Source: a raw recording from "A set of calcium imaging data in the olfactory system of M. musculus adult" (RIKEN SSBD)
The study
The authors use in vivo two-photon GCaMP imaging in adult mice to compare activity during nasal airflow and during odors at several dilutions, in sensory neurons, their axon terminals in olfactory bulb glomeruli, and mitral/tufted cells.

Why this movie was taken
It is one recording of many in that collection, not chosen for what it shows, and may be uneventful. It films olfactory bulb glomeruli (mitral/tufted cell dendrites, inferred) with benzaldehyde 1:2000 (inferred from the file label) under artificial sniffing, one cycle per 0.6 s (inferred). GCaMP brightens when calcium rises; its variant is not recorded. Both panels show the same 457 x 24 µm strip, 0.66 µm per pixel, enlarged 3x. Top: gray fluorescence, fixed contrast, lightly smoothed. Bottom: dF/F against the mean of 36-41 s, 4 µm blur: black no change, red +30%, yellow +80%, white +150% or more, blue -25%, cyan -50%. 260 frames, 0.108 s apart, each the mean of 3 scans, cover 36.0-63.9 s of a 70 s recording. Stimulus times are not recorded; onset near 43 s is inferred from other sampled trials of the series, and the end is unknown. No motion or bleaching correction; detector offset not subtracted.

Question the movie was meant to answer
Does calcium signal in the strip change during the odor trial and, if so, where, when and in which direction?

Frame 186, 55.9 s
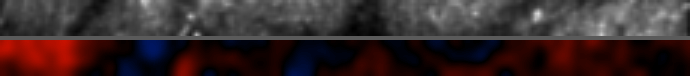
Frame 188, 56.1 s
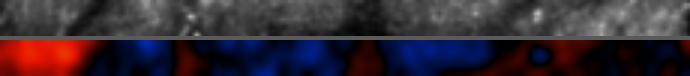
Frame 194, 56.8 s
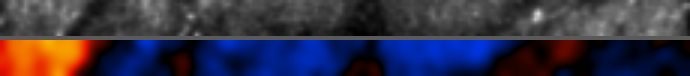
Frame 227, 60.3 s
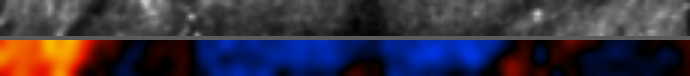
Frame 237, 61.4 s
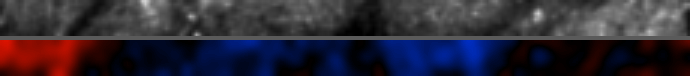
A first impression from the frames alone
One glomerulus is driven a second time after its main response has collapsed. Frames: near-end tufts fall to about +15-20% near 56.0 s, then rebuild over several sniffs to about +88% near 58.6 s and fade to about +6% by 63.9 s. The rest of the strip is near or below baseline. A waxing and waning second wave after a deep minimum is hard to explain by slow calcium clearance or by residual odor that only decays. By the notes, airflow alone gives no such wave in these tufts. Inference: odor washing out of the mucus could meet sensory axons recovering from adaptation, depolarization block or presynaptic inhibition. A rebound within the tuft or a real off-response is also possible. This is a single trial.

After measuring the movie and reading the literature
One glomerulus re-activates after its odor response falls
In one recording of a mouse's smell center, one of five measured spots dropped to under half of its late odor signal as the stimulus apparently ended, then brightened again for several seconds in step with each artificial sniff, while the other four did not; why it did so is untested.

What cannot be tested comes first: there is one odor trial, no blank-valve trial, no odor or flow trace and no sensory-axon recording of this glomerulus. The event can be established, but not its repeatability or cause.

The event is real in this trial. The near-end glomerulus, 1 of 5 regions measured, declines through the odor period, drops at about 55.5 s to a little under half of its last level, rises for about 2.5 s and fades by 63.9 s. The wave stands about 32 baseline SD above both the trough before and the level after; the other four regions in this trial and all five in the airflow trial stay within about 3 SD. It keeps the spatial map of the first response (r = 0.98), without motion or saturation. Averaging three scans per frame blurs sniff peaks but cannot create it, and it is present before normalization.

The second wave is paced by sniffs: 12 successive peaks lie 0.57-0.62 s apart. Slow calcium clearance is therefore excluded. With increased airflow alone, the same glomerulus shows no wave, so odor is needed in this pair of trials. A fall near 55.5 s occurs in both movies, suggesting that flow, and perhaps odor, steps down then; this is inferred.

One added measurement is the sniff phase. Relative to the far end in the same frames, the near end moves by about -58 degrees across the step (95% about +/-16) with odor and -10 (+/-40) without. Against G4 the two trials are not separable, because G4 hardly follows sniffs then. Phase was already drifting during odor, the sign is ambiguous by one cycle, and slower odor transit at lower flow could produce it.

The best account is residual benzaldehyde inhaled as sensitivity recovers (about 0.5, inferred). A late slug of odor from the delivery line (about 0.25) and a true off-response or rebound (about 0.2) remain open. Against the off-response, the rebound only regains the level of about 3 s before the step. 'Driven a second time' is supported as sniff-paced, odor-dependent activity; the mechanisms proposed by the first reader are untested.

The nearest paper opened, PMC3578271, reports OFF responses in 2% of 91 responding mouse glomerular regions and rebounds after inhibition. What is left as new is a sniff-paced second wave with a changed phase after strong excitation, in one glomerulus of one trial. The source paper was not found; its Fig. 4E-G or S3H may plot this recording.

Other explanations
1. Delivery hydraulics, a late slug of odor from dead volume (about 0.25). For: smooth rise and fall over many sniffs. Against: 0 of 4 other regions rise, but they respond to airflow and may be insensitive to this odor. Untested: no odor trace.
2. True off-response or rebound from inhibition, presynaptic inhibition or depolarization block (about 0.2). For: growth over ~2.5 s, changed sniff phase. Against: one trial; the rebound only regains the level of about 3 s before the end; no sensory-axon data; the phase jump could come from slower odor transit at lower flow.
3. Airflow or mechanical response (about 0.03). Against: near end stays at -4 to -8% at 56.5-60 s in the airflow trial.
4. Motion, focus, bleaching or light from neighbors (about 0.02). Against: stable map, sharp border, G3 and G4 negative.
5. Slow calcium clearance: rejected, since an extrapolated fall predicts ~0 at 58.6 s against 1.85 seen, and the cycle mean rises almost threefold from its trough.

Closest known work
Nearest: PMC3578271 (passages opened), calcium imaging of mouse olfactory bulb juxtaglomerular cells and glomerular regions. Same: calcium rises at odor offset (OFF responses in 3% of responding cells and 2% of 91 responding glomerular regions), and 4 of 7 odor-inhibited neurons fired above baseline after odor. Differs: here the glomerulus was strongly excited first, fell, and rose again sniff by sniff with a changed phase. That combination is what remains as new.
PMC6397952 (passages opened): mitral/tufted cells selective for concentration decrements within a sniff; no multi-second wave in the passages seen.
PMC8059884 (passages opened): glutamate drive to mitral/tufted cells, with some slow returns after offset; no second wave in the passages seen.
PMC8474650 (passages opened): mitral/tufted adaptation; cites substantial sensory-neuron recovery with a 6 s gap.
PMC3027679 (passages opened): nasal flow rate reshapes bulb odor responses in rat.
PMC5960692 (abstract opening only): odor-specific post-stimulus responses in fly sensory axons and projection neurons.

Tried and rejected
Rejected as causes: drift, saturation, repeated frames, neighbor light, slow clearance.
Processing: each frame averages 3 scans (0.108 s, about 5.6 frames per sniff). This blunts sniff peaks but cannot make a wave lasting seconds; the measured 1.66 Hz matches the inferred 0.6 s cycle in both movies. The wave is in the unnormalized gray channel, so the dF/F baseline did not create it; black level and baseline affect its percentage. The excerpt stops at 63.9 of 70 s, so full return to baseline is not seen; earlier trials in the series are not shown.
Against my reading or weakening it: the rebound exceeds only the last ~2 s of the odor response; the phase was already drifting during odor (-40 to -59 deg against the far end); the far end itself advances about 40 deg at the step in both movies by fixed-frequency fits; G4 and G3 modulation is 0.01-0.02 at 56.6-60.6 s and G4 peak-lag R is 0.55, so near-antiphase with G4 is not secure and my earlier wording of it is withdrawn; airflow phase values after the step are noisy (R 0.44-0.52 for the near end); direction of the phase jump is ambiguous by a cycle. Whole-left-half image correlation falls as low as 0.25 when the pattern brightens, so motion was judged mainly on the right half (0.71-0.88 during the odor, 0.93-0.98 from 56 s).

